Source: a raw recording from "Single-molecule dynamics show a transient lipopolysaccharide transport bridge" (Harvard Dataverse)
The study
The authors image bacteria, inferred to be live Escherichia coli, with one dye-labelled subunit (LptA, B, C, D or E) of the machine that carries LPS from the inner to the outer membrane. Some sets record movement, others spot lifetimes, under several conditions with controls.

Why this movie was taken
It is one of several recordings of labelled LptC, the inner-membrane-anchored subunit, in cells carrying arabinose-inducible LptC(G153R), a mutant with disrupted binding to LptA. The file name indicates arabinose was added (concentration unknown); uninduced cells are the control. Yellow to white: labelled LptC by TIRF, which lights only the cell side next to the coverslip. Blue: cell bodies from one inverted phase-contrast still taken about 18 s earlier and repeated in every frame, so it cannot show change and may be offset. No stimulus during the movie. 150 frames, 0.10 s apart, 0 to 15.2 s, the start of a 41 s recording. Spot-rich 30.7 µm crop, 0.080 µm per pixel, smoothed, static background subtracted, fixed contrast, no bleach or drift correction. Spots can vanish by bleaching, blinking or leaving the lit zone; some may be dye on the glass.

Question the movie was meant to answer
How do labelled LptC spots behave over time, moving or staying in place, when LptC(G153R) is induced, compared with uninduced cells?

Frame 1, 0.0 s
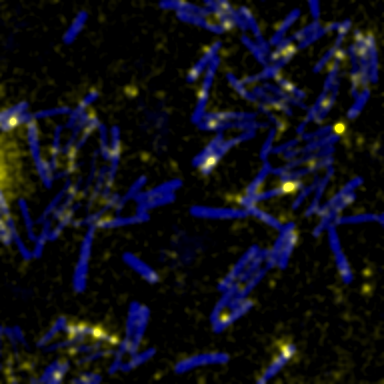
In these bacteria, inferred to be *E. coli*, the Lpt machine carries LPS across the periplasm to the outer membrane. From other work, the ATPase LptB, with LptF and LptG, extracts LPS from the inner membrane and pushes it through LptC's periplasmic domain, onto LptA and on to LptD/E in the outer membrane. LptC has a single membrane anchor, so its motion can hint at assembly: joined through LptA to slow-moving LptD/E, it should stay nearly in place, whereas unbridged it should diffuse in the inner membrane. LptC(G153R) binds LptA poorly, and once induced it probably competes for places in the machine or fails to bridge. The movie asks whether labelled LptC then moves more than in uninduced cells.

At the start, LptC appears as sparse, separate spots on some cells, with fainter, uneven signal along others, while many cells show almost none on their glass-facing side. That patchiness may reflect uneven labelling or contact with the glass as much as LptC abundance. The brightest spots, such as the one at the edge of the packed cells, may hold several dyes or be dye on the glass, as isolated spots away from cells probably are. One frame cannot separate bridged from diffusing LptC.

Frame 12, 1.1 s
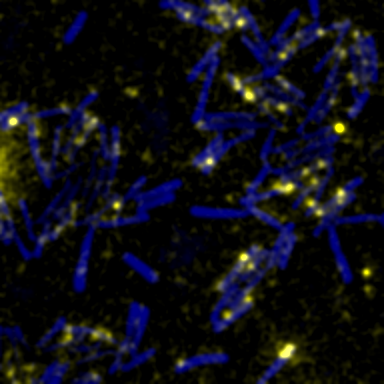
Much of the LptC in these cells behaves as a mobile inner-membrane protein: within 1.1 s, the spot pattern in many cells is rearranged while the cells themselves are taken as still. In the packed group, one cell almost without signal at the start gains bright LptC by 0.4 s, which then shifts between patches along its length. Bleaching cannot produce such gains. LptC probably diffuses around the membrane into the lit side, although blinking could contribute, so the initial patchiness was partly momentary. In other work, a single-helix test protein in the *E. coli* inner membrane moved at 0.05 to 0.4 µm²/s (PMC4276291). Even 0.1 µm²/s, a cautious value for LptC, would carry a molecule over half a micrometre in this time.

Some signal stays put. One spot at the edge of the left-hand group is absent at first, switches on within a single frame at 0.1 s and then holds within 0.1 µm, as bridged LptC would, but a blinking dye stuck there could too. The unchanged spot at the packed cells' edge looks more like dye on the glass. Mobile LptC fits lost bridging, but without the uninduced control, LptC(G153R) cannot be credited.

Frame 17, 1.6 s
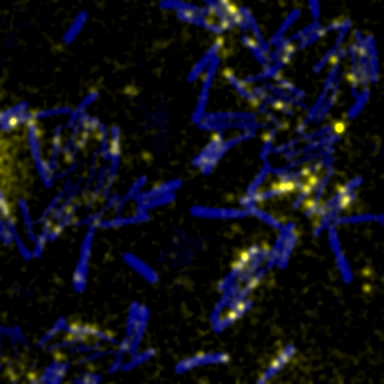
LptC keeps redistributing within individual cells, mostly over tenths of a second, while one held focus ends abruptly. In the lone cell below the packed group, LptC concentrated at one pole until 1.3 s fades there by 1.4 s and lies strung along the cell body by 1.5 s, more than 1 µm from the pole. Free single-helix proteins at 0.1 to 0.4 µm²/s would typically cover only about 0.35 to 0.7 µm in 0.3 s. Probably the pole's molecules dispersed, bleached or left the lit zone, leaving other LptC to dominate. A nearby short cell shows why spots should not simply be joined up: its signal switches from one pole to the other, over 3 µm, within about 0.2 s, probably reflecting different molecules.

Other LptC persists. One cell in the packed group keeps a bright, fluctuating patch throughout, and the bright spot at the far edge of the left-hand group stays put. By contrast, the left-hand group's other fixed focus, steady since 0.1 s, vanishes within one frame at 1.4 s without shifting first. That step suggests a dye going dark, though fast release cannot be excluded. Bridging or clustering could hold LptC, so the population looks mixed; this still cannot be tied to LptC(G153R).

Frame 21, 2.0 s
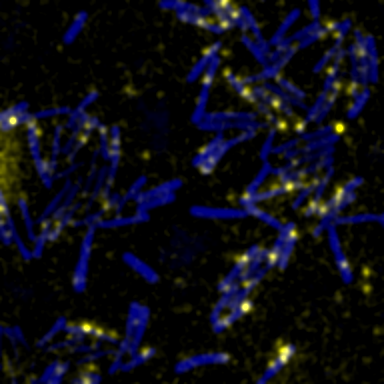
LptC now separates more clearly into held and exchanging signal. In the packed group, the persistent patch in one cell loses its brighter partner by 1.7 s, and the spot that remains stays within roughly 0.1 µm through 2.0 s. LptC diffusing at 0.1 µm²/s would typically cover about 0.4 µm in that time, so this LptC is probably anchored, as bridging to LptD/E could do, or clustered. Its partner may have diffused away, blinked or bleached.

The lone rod below shows exchange: LptC strung along its body regains a bright focus toward one pole by 1.9 s. The recovery weakens pole bleaching as a sufficient explanation for the earlier shift. Other LptC spots appear and hold for only 0.1 to 0.3 s so far, including one on a cell below the packed group from 1.8 s, too briefly to call bridged.

Some LptC thus remains nearly immobile in induced cells, perhaps because wild-type bridges persist alongside LptC(G153R); this remains a guess without the control.

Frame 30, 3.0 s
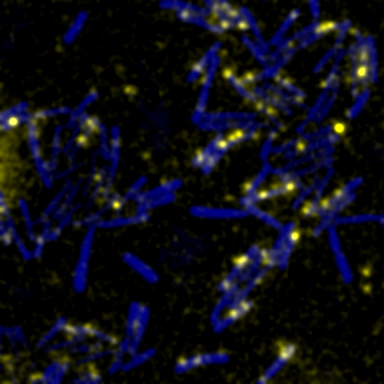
LptC now shows three behaviours: long holds, shorter stays and continued exchange. The persistent spot in the packed group stays within about 0.1 µm through 3.0 s, where diffusion at 0.1 µm²/s would typically give about 0.6 µm in one second, strengthening the case for anchoring. From 2.2 s the same cell holds a second LptC focus about 2 µm away, which dims but barely moves. Below that group, another bright focus keeps its place from 2.2 to 2.7 s and is lost by 2.9 s. It could be LptC detaching from a partner, but bleaching, blinking or separation of several molecules fits too.

At the edge of the left-hand group, the focus that vanished at 1.4 s switches back on at 3.0 s in the same place and at similar brightness. A dye blinking at a fixed site is the simplest reading, though a new LptC docking on the same partner would look alike.

Just left of the packed group, LptC brightens along two short, adjoining cells, reaching the end nearer that group by 2.7 s and forming a string of foci there by 3.0 s. Bleaching cannot add signal, so mobile LptC probably enters the lit membrane there. Without the control, LptC(G153R)'s part remains a guess.

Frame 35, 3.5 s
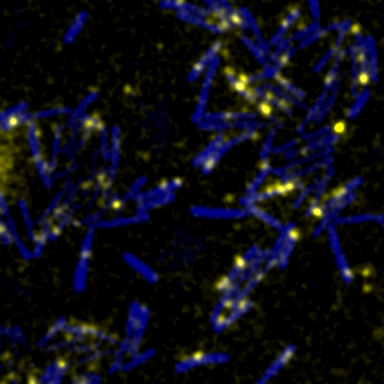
LptC keeps trading between short-lived positions and longer holds. In the two short cells left of the packed group, it is lost from the end nearer the group by 3.2 s while the opposite end brightens, then fades there by 3.5 s. The ends are about 3 µm apart, so these are probably different molecules exchanging with the unlit membrane, with some bleaching, rather than one set crossing.

Held LptC persists within the packed group. The long-lived focus still does not move measurably, and a second one beside it stays put from 3.2 s, whereas the partner about 2 µm away is lost or displaced by 3.5 s. In the group's upper left, two foci brighten with little movement, consistent with mobile LptC arriving and being held. At its right side, a focus elongates at 3.2 s, then settles about 0.6 µm away, either a released molecule stopping again or one fading as another appears.

Such short holds could be brief LptA contacts, but clustering fits too, and LptC(G153R)'s effect remains untested here.

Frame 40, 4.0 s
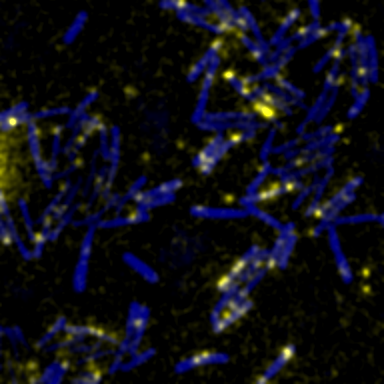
LptC continues to exchange between brief stops while a few foci hold, and two sudden losses show how ambiguous spot disappearance is. The brightest spot, at the packed cells' edge, becomes much fainter between 3.7 and 3.8 s without shifting. That suggests bleaching or blinking of some, but not all, of its dyes rather than LptC diffusing away, and probably more than one dye was present. The left-hand group's fixed focus, back since 3.0 s, disappears within one frame at 3.9 s, its second such loss. Repeated on-off steps at one place favour a blinking dye or a reoccupied site over one continuous bridge.

In the group's upper left, LptC brightens at a cell pole at 3.7 s and stays there through 4.0 s, while a bright focus about 1.8 µm away dims. Both are visible together, so this is not one molecule moving between them. On a cell just below, LptC likewise gains a focus at 3.7 s that barely moves for 0.3 s. Lower in the group, one focus holds at the end of a cell while LptC elsewhere along it dims and rearranges.

Held and mobile LptC thus coexist within one cell, as partial bridging or clustering could produce; the induced mutant's contribution remains unresolved.

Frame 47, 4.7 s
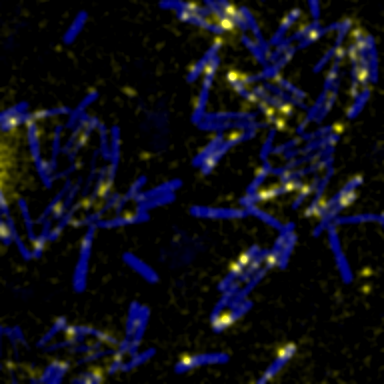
Bright LptC accumulations can disperse within tenths of a second while other foci persist. In the packed group's upper half, the dense LptC patch splits into two foci by 4.1 s and fades by 4.2 s. LptC there then becomes elongated at 4.5 s and forms three foci about 1.3 µm apart by 4.7 s. The patch was therefore probably a chance crowd of mobile molecules rather than one stable assembly, though bleaching or blinking could add to the loss, and the later foci may be new arrivals.

In the cells above the packed group, LptC that was spread over several cells concentrates from 4.4 s into one of the brightest foci in view by 4.6 s. Bleaching cannot do this, so molecules gather there or dark dyes recover.

By contrast, the long-lived focus in the packed group still does not move, and a new one beside it persists from 4.2 s, shifting by up to about 0.4 µm. The nearby polar focus shifts only about 0.3 µm over 0.7 s, compared with about 0.5 µm expected at 0.1 µm²/s; slow diffusion, loose tethering or confinement at the pole could each explain this.

Below, LptC gathers at one cell end by 4.3 s and stays through 4.7 s. Persistence separates held from passing LptC better than brightness does, but cannot identify bridges or an LptC(G153R) effect.

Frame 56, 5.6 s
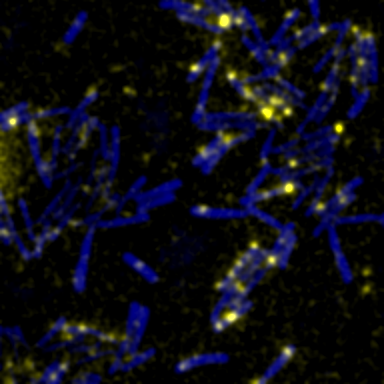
LptC keeps exchanging, but some of the molecules crowding the packed group's upper half now stay in place. Five foci lie there at 5.0 s; one is lost by 5.1 s, two merge into one bright focus by 5.3 s, and the right-hand one stays within about 0.2 µm from 5.0 to 5.6 s, against about 0.5 µm expected at 0.1 µm²/s. Mobile LptC probably passes among held molecules in these heavily labelled, closely packed cells, so the crowd need not be purely a chance one.

The long-lived focus lower in the group brightens by 5.1 s without moving while LptC beside it fades, so another molecule may have joined it or a dye recovered. In the cells above the packed group, the bright accumulation formed at 4.5 s keeps its place through 5.6 s; its broad, changing outline suggests several crowded molecules rather than one bridge. In the cells below, two foci on the upper cell give way to a string of LptC along some 4 µm by 5.5 s, which suggests redistribution, although separate arrivals could look alike. The accumulation at the lower cell end remains.

At the packed group's edge, a spot dims by 5.3 s and recovers in place by 5.6 s, favouring blinking there. LptC(G153R)'s share remains unknown.

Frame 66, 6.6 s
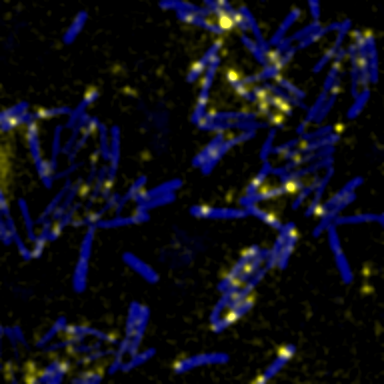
LptC holds in these cells vary in length: some outlast the second while others end. In the packed group's upper half, the right-hand focus that held until 5.6 s is lost by 5.9 s. The crowd resolves into about four foci by 6.1 s, then rearranges again. Its neighbour dims but stays within roughly 0.3 µm until 6.4 s. These losses could be release, bleaching or blinking, so hold length is not yet binding time.

LptC at the nearby pole stays within about 0.15 µm throughout, against some 0.6 µm expected at 0.1 µm²/s, which now favours anchoring over slow diffusion; several dyes crowded at the pole could also look fixed. The long-lived focus lower down dims by 5.9 s and brightens in place by 6.3 s. A bright focus in the cells below fades at 6.4 s and returns by 6.6 s. Blinking or replacement at a persistent site fits both.

On another cell, a focus shifts about 0.5 µm between 6.1 and 6.6 s, consistent with diffusion. Nothing here isolates LptC(G153R)'s effect.

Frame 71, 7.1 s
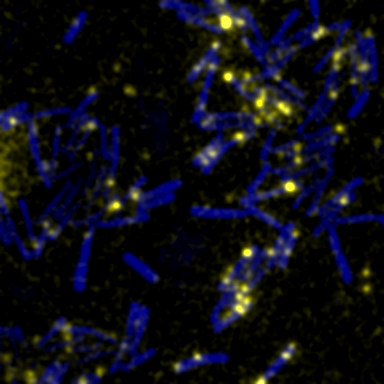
LptC continues to occupy stable positions while mobile LptC passes through. At the edge of the left-hand group, a dim focus at 6.8 s is bright by 6.9 s and stays within about 0.1 µm to 7.1 s. It is not a new site: it matches, within about 0.1 µm, the focus seen from 0.1 to 1.3 s and again from 3.0 to 3.8 s. Such return to one spot fits a blinking dye on held or stuck LptC, or a lasting docking partner that is refilled; fresh capture at a random place is unlikely. In the short pair left of the packed group, another focus strengthens at 6.8 s and also holds, though 0.3 s is too short to infer bridging.

The long-lived focus still does not move, although LptC elsewhere along its cell gathers at 6.7 s and disperses or goes dark by 6.8 s.

The polar focus above, nearly still until 6.6 s, now shifts about 0.35 µm over 0.5 s while the long-lived focus stays fixed. Stage drift cannot explain that, so loose tethering, slow diffusion or turnover among crowded molecules is more likely than firm anchoring. Exchange and holding persist together, but LptC(G153R)'s effect still needs the control.

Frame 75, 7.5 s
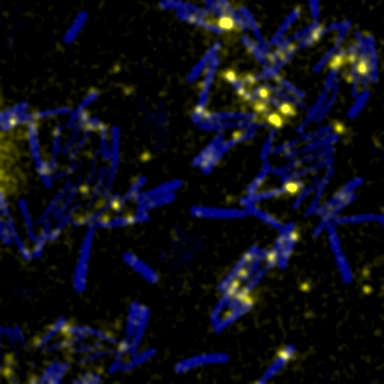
LptC in the packed group's upper half goes from a shifting crowd to separate, clearer foci. Its elongated patch becomes a diagonal string at 7.2 s. By 7.3 s one bright focus stands apart and another lies at the crowd's lower end; both persist to 7.5 s, shifting about 0.2 to 0.3 µm. At 0.1 µm²/s about 0.3 µm is expected, so slow diffusion explains this as well as capture does.

At the edge of the left-hand group, the bright focus that returned at 6.8 s holds within about 0.1 µm as its neighbour fades. Its 0.7 s stay (expected about 0.5 µm) again marks a fixed site, whether bridged, clustered or stuck. The short pair's focus dims by 7.5 s but stays within about 0.2 µm of its 6.8 s position, a hold of similar length.

One rod at the bottom loses its mid-body focus, then its polar one, leaving almost no visible LptC; bleaching or exit from the lit membrane could explain this. Fresh spots away from cells also show that brief appearances need not be membrane LptC. LptC(G153R)'s effect remains untested.

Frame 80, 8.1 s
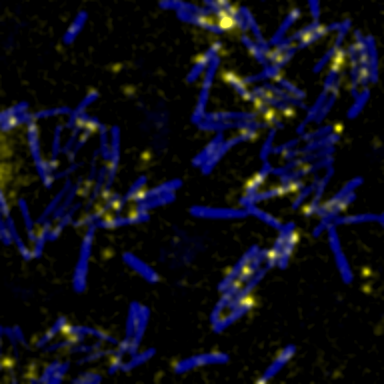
The longest hold of LptC in the packed group breaks up here while others continue. The bright focus at a cell's end has stayed in one place since the first frame, nearly 8 s, where 0.1 µm²/s would predict about 1.8 µm. It elongates at 7.7 s, shifts about 0.3 µm and dims from 8.0 s, and leaves a weaker remnant with LptC strung over about 1 µm by 8.1 s. Partial release fits, since a dye merely going dark should not shift, but dye loss revealing neighbouring mobile LptC could look similar. The adjoining cell gains two foci from 7.9 s, showing that LptC still enters the lit membrane.

In the packed group's upper half, the bright focus at the crowd's lower end shrinks sharply between 7.8 and 7.9 s, and its neighbour dims too, but both stay visible near the same places to 8.1 s. Some molecules there are probably lost or go dark while others remain.

At the edge of the left-hand group, the fixed focus stays within about 0.1 µm while LptC brightens around it. Over the 1.3 s since its return, 0.1 µm²/s predicts about 0.7 µm, favouring anchored or stuck LptC, though LptC(G153R)'s contribution remains unresolved.

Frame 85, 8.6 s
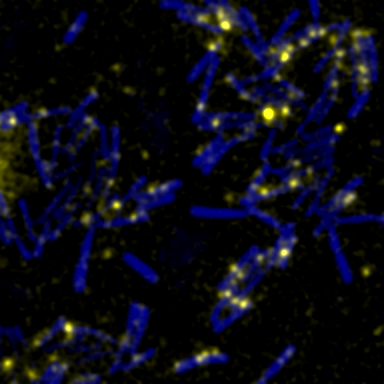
LptC in the packed group's upper half collects at one position while its occupancy of the cell pole ends. At the pole, LptC brightens by 8.2 s, stays nearly in place, then fades between 8.4 and 8.6 s. At the crowd's lower end, irregular LptC becomes one round, very bright focus by 8.5 s, within about 0.2 µm of the focus left there at 8.1 s. Mobile molecules joining a held cluster fit, as does dye recovery or chance overlap, so occupancy of a place can outlast its swings in brightness.

Lower in the group, the remnant of the long-lived focus almost disappears at 8.3 s, then a weaker focus reappears nearby and drifts by about 0.3 µm to 8.6 s. The firm hold has ended there, although some LptC lingers.

Elsewhere LptC still moves: the lone curved rod at the bottom gains a string of signal from 8.4 s, and a focus in the cells above it spreads into several by 8.6 s. The left-hand group's focus holds within about 0.1 µm as neighbours fade, 1.8 s since its return, supporting a fixed site. LptC(G153R)'s share remains unknown.

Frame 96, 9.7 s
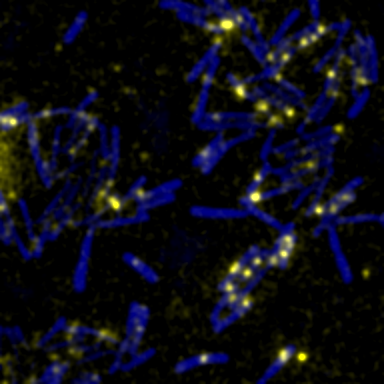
The very bright LptC focus in the packed group's upper half proves to be unstable. It spreads by 8.8 s, dims by 9.0 s, and is compact and bright again almost in place at 9.2 s. By 9.3 s LptC lies strung along some 5 µm there, then one bright focus appears about 0.7 µm away at 9.5 s, and several separate foci by 9.7 s. A shifting crowd of mobile LptC around a briefly favoured site fits best, with blinking and overlap adding to the swings.

Lower down, the place held for nearly 8 s by the long-lived focus is almost empty from 8.8 s and does not refill. At the opposite end of that cell, LptC disperses along the body by 9.0 s, then gathers from 9.3 s into a bright, steady focus about 2.9 µm from the old one. Bleaching cannot produce this gain, so fresh molecules or recovering dyes must contribute.

The left-hand group's focus persists, although elongated from 9.1 s as other LptC comes close. It is now 2.9 s since its return (about 1.1 µm expected at 0.1 µm²/s), favouring a fixed site, whether anchored, clustered or stuck. LptC(G153R)'s share remains unknown.

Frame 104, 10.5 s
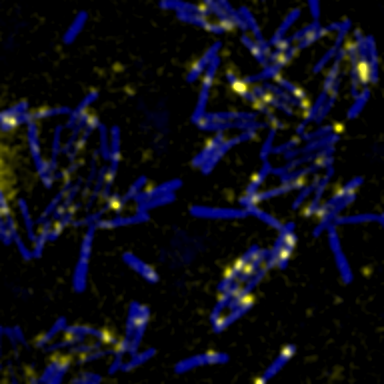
LptC persists at one position in the packed group's upper half while a neighbouring accumulation disperses. The focus near the cell pole stretches toward that pole, with a second focus visible there at 10.0 s, then is compact by 10.2 s and stays within about 0.1 µm to 10.5 s. The stretching suggests several molecules crowded together rather than one bridge, and 0.3 s is too short to separate capture from chance. A second focus about 2 µm away brightens by 9.8 s, thins out from 10.2 s and leaves scattered LptC, as mobile molecules would.

At the group's right edge, LptC builds up in a cell from 9.8 s into a very bright patch elongated along the cell by 10.4 s, so fresh molecules or recovering dyes must contribute. In the lower half, the focus that formed at 9.3 s, at the cell end opposite the vanished long-lived one, dims, recovers by 10.1 s and dims again without moving, favouring blinking or turnover at one place. The old site stays empty, so the cell's held LptC did not simply recover there.

The left-hand focus becomes compact again and holds, 3.7 s since its return, as an anchored or stuck emitter would. LptC(G153R)'s share remains unresolved.

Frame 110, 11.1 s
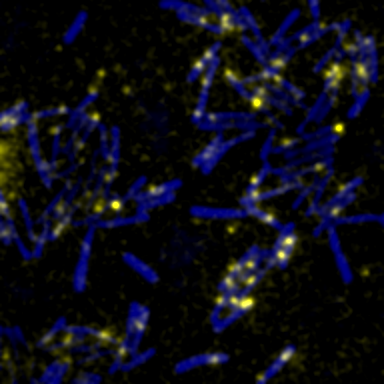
LptC in the packed group's upper half leaves the position it held for about 0.4 s and concentrates elsewhere in the same cell or its neighbour. The focus near the pole stays put to 10.6 s, stretches and dims at 10.7 s, and is a string along the cell by 10.8 s. By 10.9 s a bright focus stands about 1.8 µm away and stays nearly in place to 11.1 s. One molecule is unlikely to cover that in 0.3 s, so several mobile LptC molecules probably dispersed while others gathered. A brief hold and a chance crowd explain the earlier focus equally well.

At the right edge, the very bright patch shrinks by 10.7 s and disperses or bleaches, while LptC builds up separately in an adjacent cell; membrane proteins should not cross between cells.

The left-hand focus still does not move, 4.3 s since its return (about 1.3 µm expected at 0.1 µm²/s), supporting anchoring, although its earlier on-off steps at the same place keep a stuck, blinking dye possible. Exchange and holding therefore still coexist, with LptC(G153R)'s share unresolved.

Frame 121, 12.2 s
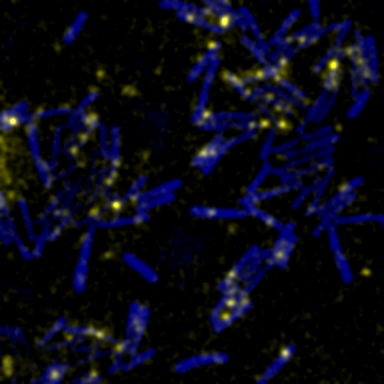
LptC in the packed group's upper half disperses again, while a nearby position becomes occupied. The compact focus spreads into a patch by 11.3 s and leaves its cells sparsely lit by 11.5 s, supporting the chance-crowd reading. Another focus appears about 1.7 µm away by 11.5 s, apparently at the end of a neighbouring cell, so it is unlikely to be the same LptC. It dims and recovers but stays within about 0.3 µm to 12.2 s (0.5 µm expected at 0.1 µm²/s), only weakly suggesting capture.

In the cells above, a focus reforms by 11.3 s where LptC was concentrated from 4.5 to about 9.7 s and holds within about 0.2 µm (0.6 µm expected). A favoured site is possible, but its changing outline suggests several crowded molecules. Below the packed group, a short cell's focus flares at 11.5 s and fades in place by 12.2 s, as dye fluctuation or transient crowding would produce.

The edge spot drops sharply at 11.2 s without moving and stays faint through 12.2 s, unlike its earlier brief dip. After the loss at 3.8 s, this second lasting step favours dyes bleaching one after another. The left-hand focus holds, 5.4 s since its return, so bridged, clustered or stuck LptC remain possible. LptC(G153R)'s effect stays unresolved.

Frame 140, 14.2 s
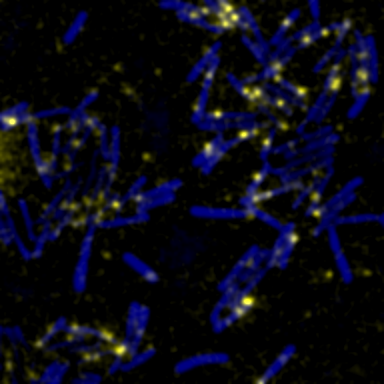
LptC in the packed group's upper half gathers into several bright foci by 12.9 s, but only one lasts. Near the end of a diagonal cell, LptC remains within about 0.3 µm to 14.2 s while dimming and changing shape (about 0.7 µm expected at 0.1 µm²/s). That suggests loose tethering or several molecules turning over at one site. A focus to its upper left keeps its place for about 1 s, fades, flares again at 13.6 s and is absent by 14.2 s, so blinking or replacement is likely.

The focus in the cells above stays compact to 12.9 s, then spreads, regathers by 13.6 s and ends as a cluster of foci. It was therefore probably a crowd of molecules around a favoured place rather than one anchored LptC.

The left-hand group's focus flickers without moving: it dims for single frames at 12.7, 13.6 and 13.9 s, recovering by the next frame each time, and dims again by 14.2 s. Recovery within 0.1 s in the same place favours blinking over bleaching or release. It is now 7.4 s since its return, so clustered, bridged or stuck LptC all remain possible, and LptC(G153R)'s effect stays untested.

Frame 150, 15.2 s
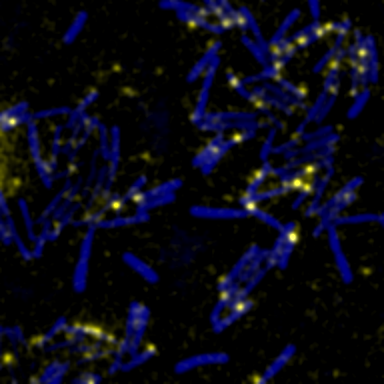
LptC ends the clip still both exchanging and reoccupying fixed positions. In the packed group's lower half, LptC fades from one end of a diagonal cell by 14.4 s and a bright focus appears toward the other by 14.7 s, about 3 µm away and too far for one molecule even at 0.4 µm²/s. That focus stays within a few tenths of a micrometre, but by 15.2 s three foci lie there, so several molecules probably gather. At a nearby cell end, LptC holds within about 0.2 µm from 14.7 s (about 0.45 µm expected).

The left-hand group's focus nearly vanishes from 14.3 to 14.6 s, then returns in place and is bright by 14.9 s. Like its earlier gaps after 1.3 and 3.8 s, this fits a blinking dye or repeated replacement at one persistent site, last reoccupied 8.4 s ago.

A bright spot away from cells lasts under 0.5 s, so brevity alone does not identify mobile membrane LptC. Induced cells thus show a mixed population; whether LptC(G153R) shifts that balance requires the uninduced control.

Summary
From other work, LptB, F and G extract LPS from the inner membrane and push it through LptC to LptA, then to LptD/E in the outer membrane. Bridged LptC should barely move, as the inner-membrane protein TolA does once linked to the outer membrane (PMC5852019), while unbridged LptC should diffuse. In these induced cells, labelled LptC is mixed throughout. Between 0 and 1.1 s, LptC already rearranges within many cells, and an almost dark cell gains signal by 0.4 s. From 4 to 12 s, LptC in the packed group's upper half repeatedly gathers and disperses, mostly as a chance crowd of mobile molecules would. In the cells above, LptC concentrates at one place from 4.5 to about 9.7 s and again from 11.2 s, then ends as several foci. Other LptC holds: a lower focus in the packed group stays within about 0.1 µm from 0 to 7.8 s, then elongates, shifts and is gone by 8.8 s. The left-hand group's focus switches on and off in one place: on at 0.1 to 1.3 s, 3.0 to 3.8 s and from 6.8 s, with a near-loss around 14.4 s. Only about 1 in 50 fixed stays on cells lasts a second or more, but bleaching and blinking make stay length an unreliable binding time.

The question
This movie answers it partly. With LptC(G153R) induced, much LptC moves or exchanges and a minority stays in place. Redistribution shows at 0 to 1.1 s, 4.0 to 4.7 s and 10.5 to 11.1 s; holding shows in the lower focus until 7.8 s. The left-hand focus also holds, but its on-off steps could be a stuck, blinking dye. Uninduced recordings of the same dataset look broadly alike: both mobile and held LptC are present, and the share of fixed stays reaching 1 s is similar (about 2 to 3% in both). A crowding-corrected comparison leans toward more movement after induction. Of the spot pairs that remain within 0.64 µm after 1 s beyond chance, about 0.3 to 0.45 are still within 0.16 µm in four induced recordings, against about 0.5 and 0.7 in two uninduced ones; fixed spots off cells give about 0.8. The ranges of uncertainty overlap for one induced recording, and cell packing differs. This fits weakened bridging but does not establish it. The held share could be remaining wild-type bridges, clusters or stuck dye, and crowded spots prevent reliable tracking of single molecules here.

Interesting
First, LptC signal returns to favoured sites. The left-hand focus reappears at the same place, within about 0.1 µm, after gaps of about 1.6 and 3 s. This could mark a lasting outer-membrane partner, or a blinking dye at the cell edge; abrupt steps and single-frame flickers lean toward blinking. Confidence is high for recurrence, low for cause. Imaging LptD alongside LptC would test it.

Second, LptC forms strings of foci roughly a micrometre apart, as in the upper-right cells at 9.7 and 15.2 s. These could reflect membrane domains or several machines, or chance among crowded molecules. Confidence is low. Sparse labelling and comparison with randomised positions would test it.

Third, cells differ: the horizontal rod left of the packed group averages about a quarter of the typical cell's LptC signal. It is nearly dark for the first 4 s, then shows foci between 4.8 and 7.0 s and briefly near 12.3 s, so its lit membrane can show LptC; few labelled molecules is likelier than no contact with the glass. Confidence in the difference is high, but not in its cause. Arabinose promoters can also switch on unevenly, so the mutant dose may vary. Tagging LptC(G153R) and relating its level to LptC mobility cell by cell would test that.

